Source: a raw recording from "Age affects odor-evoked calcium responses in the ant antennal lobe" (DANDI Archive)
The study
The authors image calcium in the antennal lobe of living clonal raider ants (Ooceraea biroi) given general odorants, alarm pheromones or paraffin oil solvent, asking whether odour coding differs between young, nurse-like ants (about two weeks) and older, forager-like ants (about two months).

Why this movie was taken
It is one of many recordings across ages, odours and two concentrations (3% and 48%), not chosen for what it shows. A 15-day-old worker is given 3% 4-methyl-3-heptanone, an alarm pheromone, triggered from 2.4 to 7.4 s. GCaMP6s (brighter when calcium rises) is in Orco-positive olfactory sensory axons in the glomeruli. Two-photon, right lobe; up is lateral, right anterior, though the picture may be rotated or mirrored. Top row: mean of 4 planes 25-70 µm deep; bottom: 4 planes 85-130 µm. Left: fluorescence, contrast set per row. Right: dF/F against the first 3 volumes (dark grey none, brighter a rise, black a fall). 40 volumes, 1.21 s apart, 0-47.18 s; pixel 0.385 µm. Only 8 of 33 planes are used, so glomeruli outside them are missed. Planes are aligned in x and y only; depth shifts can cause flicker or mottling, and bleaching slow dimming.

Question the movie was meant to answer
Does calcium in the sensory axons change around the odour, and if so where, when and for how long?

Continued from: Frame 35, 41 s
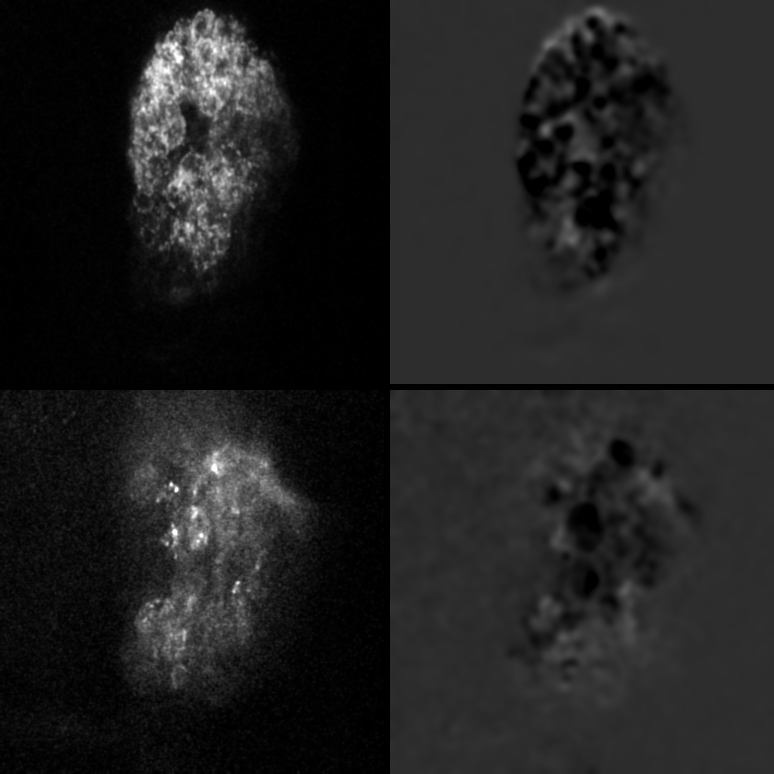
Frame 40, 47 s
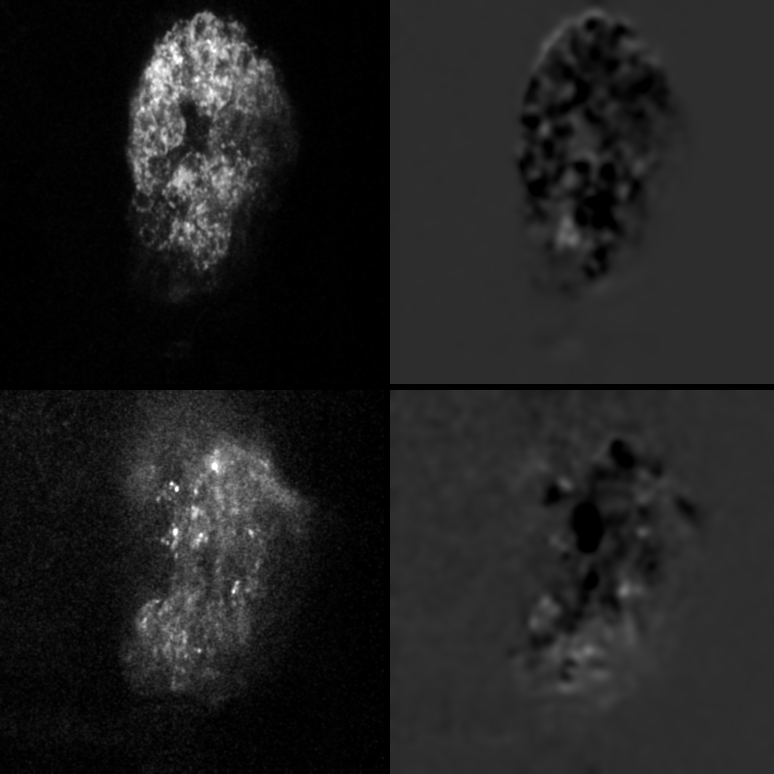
The sensory axons end the recording without a convincing new odour response, almost 40 s after the valve closed, and the lobe has not settled back to its baseline depth. At 45 s the terminals beside the deep ring and the inner axon bundle lose their rises, and the patches on the opposite side break up. All recover at 46 s, when the ring's fall also partly hollows, and most weaken again by 47 s. Such shared swings favour movement over independent firing.

Brightening near the deep tapered end grows patchily by 46-47 s, weakening my 41 s suggestion that residual calcium there had cleared. It spans several glomeruli without a returning curved patch, so late pheromone input is unlikely. The small shallow rise fades at 42 and 45 s and returns, so it too is poor evidence for firing.

Overall, the deep curved glomerulus near the tapered end is the strongest candidate for pheromone input: it rose most, brightened as a whole rim, and matches the place and timing of a much larger response in another ant given a higher dose. The shallow two-part rise is an earlier, weaker candidate. Movement leaves the duration of both unresolved.

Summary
In the antennal lobe, Orco-positive sensory axons bring odour input to glomeruli. Spikes open calcium channels in their terminals, and GCaMP6s reports the calcium that drives transmitter release onto projection neurons and local interneurons. From 0 to 2.4 s the lobe rested with a mottled, unsteady baseline. The alarm pheromone was triggered from 2.4 to 7.4 s. A two-part, glomerulus-sized patch of shallow terminals stood out by 5 s, held about 25% above baseline at its brighter spot through 12 s, and shrank to a spot at 13 s as the tissue shifted; traces lasted to about 21 s. A deep, curved glomerulus near the tapered end rose from about 6 s, strengthened after the valve closed to nearly 50% at 10-12 s, and stayed visible, with a dip and recovery, to about 21 s. It vanished at 24-25 s and returned weakly around 27-34 s, both with changes of slice, so its true duration is uncertain. From 24 s, and especially after 27 s, paired rises and falls across the lobe probably came mainly from movement in depth. The lobe did not settle back to its baseline position.

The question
The movie answers it largely for where and when, but not for how long. Calcium probably rises in a small subset of sensory axons. The best candidate is the deep glomerulus near the tapered end: it has the largest rise, its rim brightens without changing pattern up to 12 s, and in another young worker given this pheromone at 48% a glomerulus at nearly the same place rose to about twice its resting signal from 5 s and stayed high for over 20 s. The shallow two-part patch, clear from about 5 s, is weaker but also has a counterpart in that ant. Frames at 24, 33 and 47 s show large changes without a new odour-like response. The sampled planes show no lobe-wide rise, but weak or unsampled glomeruli could be missed. A second ant given 3% showed only a weak, uncertain rise in a similar deep place. One trial, without a solvent comparison, cannot prove odour specificity or show an effect of age.

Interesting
1. Many glomeruli hold labelled terminals at their rims, while one shallow glomerulus is compact and evenly filled until movement blurs it. This may mean different layering of sensory input. I am fairly sure of the contrast, less so of its meaning. High-resolution stacks with synaptic and projection-neuron labels would test it.

2. The deep glomerulus peaks after the valve closes and outlasts it by many seconds. Its receptors may shut off slowly, calcium may clear slowly, or pheromone may linger. In fruit flies, calcium in some sensory axons also outlasts the odour (PMC5960692), and the ant given 48% shows a similar lasting signal. I am fairly confident that it outlasts the odour, less so of its duration or cause, because movement distorts the decay. Repeated trials with solvent controls, a vapour sensor and alignment in depth would help.

3. The lobe's largest shallow shifts between volumes came before any odour, at 1-2 s, so the pheromone is not needed to move the tissue. What differs after about 26 s is a more lasting offset from the baseline slice. Muscle activity, haemolymph pumping or slow drift of the preparation could cause it; a link to odour is a guess. Filming the body during pheromone and solvent trials, with a calcium-insensitive second fluorophore, would separate these.

